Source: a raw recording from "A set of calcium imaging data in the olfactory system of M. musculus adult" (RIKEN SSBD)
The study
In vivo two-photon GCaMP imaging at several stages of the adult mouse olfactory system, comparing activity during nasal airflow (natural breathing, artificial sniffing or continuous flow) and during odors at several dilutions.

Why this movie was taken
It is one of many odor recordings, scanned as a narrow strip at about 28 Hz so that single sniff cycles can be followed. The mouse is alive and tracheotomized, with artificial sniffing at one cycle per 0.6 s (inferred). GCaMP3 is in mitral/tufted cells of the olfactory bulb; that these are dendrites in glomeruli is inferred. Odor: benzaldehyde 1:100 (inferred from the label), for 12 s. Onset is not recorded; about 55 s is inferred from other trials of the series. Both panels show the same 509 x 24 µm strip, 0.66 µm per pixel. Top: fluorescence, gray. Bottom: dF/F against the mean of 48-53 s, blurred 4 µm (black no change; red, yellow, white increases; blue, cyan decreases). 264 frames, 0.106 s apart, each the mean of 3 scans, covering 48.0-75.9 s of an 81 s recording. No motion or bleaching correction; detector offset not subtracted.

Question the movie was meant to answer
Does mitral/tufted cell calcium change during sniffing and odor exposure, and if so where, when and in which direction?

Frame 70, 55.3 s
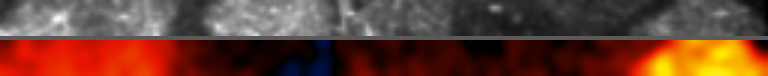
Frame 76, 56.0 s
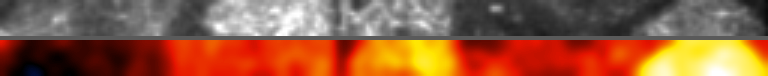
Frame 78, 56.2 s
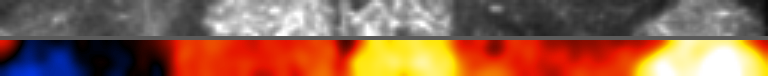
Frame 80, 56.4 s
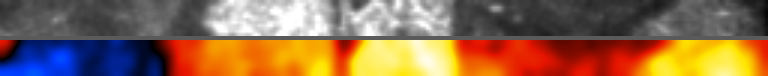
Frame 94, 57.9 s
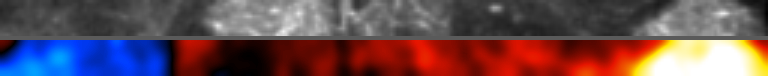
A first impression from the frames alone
One odor burst turns into suppression that lasts beyond the odor. Seen: calcium jumps to about 30% above the mean at 55.3 s, is back near baseline by 56.0 s and is below it from 56.2 s. It reaches about 34% below by 62 s, loses its sniff rhythm, and is still about 32% below at 75.9 s, more than 8 s after the far-right odor response ended. Neighboring glomeruli keep cycling throughout. Known: mitral/tufted suppression usually comes with reduced glutamate input, and lateral inhibition is also possible. Inference: a brief strong activation may adapt or block the receptor neurons that also carry the airflow drive, so the odor switches off the airflow response of this glomerulus. The notes say the sequence repeats in three further trials, which argues against drift as the main cause.

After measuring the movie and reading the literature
Odor silences an airflow-driven patch after one burst
In all four recordings of one mouse brain field smelling benzaldehyde, one patch of output-cell dendrites that normally pulses with each sniff fires once at odor onset, then almost stops pulsing and stays dim until the excerpt ends more than eight seconds after the odor, when a weak pulse is returning; the cause was not tested.

What was not tested comes first. There is no receptor-neuron signal, drug, airflow trace, focus measurement or dose series, so the mechanism is inference. The claim covers one patch of dendrites, in 4 of 4 trials, in one field with one odor and dilution.

Before odor, this left patch pulses with every artificial sniff, about 14% in amplitude. At the inferred onset of benzaldehyde it bursts to +47 to +58% (the first reader's +30% is the rising edge in trial 6). In trial 6 calcium falls through baseline in 0.74 s. It settles at -32 to -36% during odor, and is lower, -36 to -41%, just after it. The sniff rhythm drops to about 1% or less, and what remains in odor has nearly the phase of the far-right glomerulus, so it may be stray light. By 73-76 s calcium is still -30 to -36%, but a rhythm of 1.6-1.9% is returning at the old lag to the bright neighbor.

The dimming fills the territory, keeps its pixel pattern and follows the odor, and brightness returns before each later trial, about 7% lower by the last. Drift or bleaching is therefore a poor main cause, although the shift in trial 8 is unbounded. Averaging three scans can blunt the burst but not produce the silence. Neighbors are not untouched: both airflow-driven ones dip after odor, and one loses most of its rhythm for some seconds. Part of the left patch's extra dip is probably stray light, because the gap falls as well.

I favor receptor neurons that fire, then block or adapt, taking their airflow signal with them (about 50%). Excitation comes first, both rhythms vanish, and odor removal gives no rebound. Papers support the parts: glutamate input adapts more at high concentration, and habituation to 30 s of odor was attributed to receptor neurons. Against it: calcium suppression in glomeruli with excitatory glutamate signals was very rare; the far-right glomerulus responds earlier and more strongly without silencing; and the burst has a slow tail. Inhibition in the bulb is the main rival (about 33%).

The nearest paper opened, PMC8059884, reports adapting, suppressive and biphasic M/T responses. Left as new, in the passages read, is the near-total loss of airflow rhythm after one burst, with silence outlasting odor. The likely source, Iwata et al. 2017, could not be opened, and the label Fig5-S5 suggests it plots this series. This is a well-measured new case of a known kind. Receptor-axon imaging of the same patch would decide the cause.

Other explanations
1. Inhibition within the bulb, about 33%. For: M/T glomeruli with reduced response at high dose were explained by inhibition, the most sensitive ones most; M/T suppression persists under GABA-B block and disappears with glutamate blockers; benzaldehyde suppressed later-activated M/T cells. Against: deepest silence comes 1-4 s after the far-right response collapses. Slow inhibition is not excluded.
2. M/T-intrinsic afterhyperpolarization, dendritic block or synaptic depression, about 11%. For: follows a burst. Against: neighbors with equal or larger bursts keep cycling in odor.
3. Direct inhibition of receptor neurons by the odorant after a brief activation, about 4%. Not distinguishable.
4. Artefact as the main cause (focus, drift, bleaching, display), about 2%. Against: odor-locked in 4 of 4 trials, brightness returns between trials, pixel pattern kept. Weak point: trial 8 shift is not bounded and focus depth was never measured.
Contributors, not main causes: scattered or neuropil light during odor probably explains part of the extra post-odor dip (the gap falls from +5 to -10%); a change of airflow after odor is untested, though neighbors still cycle, so sniffing did not stop.

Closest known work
Nearest opened: PMC8059884, two-photon glutamate and calcium imaging of M/T tufts: adapting, suppressive and biphasic responses, more adaptation at higher concentration, calcium suppression mostly matched by glutamate loss. Left as new relative to the passages read: one burst followed by near-total loss of airflow rhythm, with sub-baseline calcium for more than 8 s after odor.
Others opened, passages only:
PMC4585128: 30-s odor depresses M/T glomerular responses for minutes, attributed to receptor neurons; tests later odor pulses, not airflow rhythm.
PMC11908152: M/T glomeruli with reduced response at high dose, explained by inhibition, and said not to be rapid adaptation.
PMC8474650: M/T output adapts more than input; 62 of 500 output measurements show complex dynamics, including suppression.
PMC8578712: drugs and M/T suppression; no post-odor silence in passages read.
PMC12236928: benzaldehyde suppresses later-activated M/T cells, on a within-sniff timescale.
PMC13116878: airflow-driven basal glomerular activity, including inhibited glomeruli.
PMC3027679: rat M/T cells follow airflow.
PMC6397952 and PMC7335155: concentration-change coding; odor antagonism. Less close.
Not openable: Lecoq 2009, PMC6666444, by title perhaps closest for the mechanism; untested.

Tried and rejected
Not run: receptor-axon signal, pharmacology, dose series and focus depth (no data here); a wider shift search for trial 8 and a gap-corrected left trace (not done). 
Rejected: bleaching as main cause (brightness returns); drift as main cause in trials 6, 7 and 9; rebound at odor end (none, while the far-right offset is clearly resolved in the same movies); left as the earliest responder (far-right is first in 4 of 4); extra post-odor dip as extra neural inhibition (the gap falls too).
Failed or incomplete runs: registration output was cut off in a check and errored; only a check is used.
Raw-data handling: each frame averages 3 scans (0.106 s), which can blunt the burst and blur latencies but cannot create seconds of silence. The 4-um blur mixes edges. Offset is not subtracted, so percentages are scale-dependent (gray panel about -49%). Colour is clipped at -50%. The strip is one plane, so depth shifts are not seen. The excerpt ends at 75.9 s of 81, so full recovery is not seen within a trial.

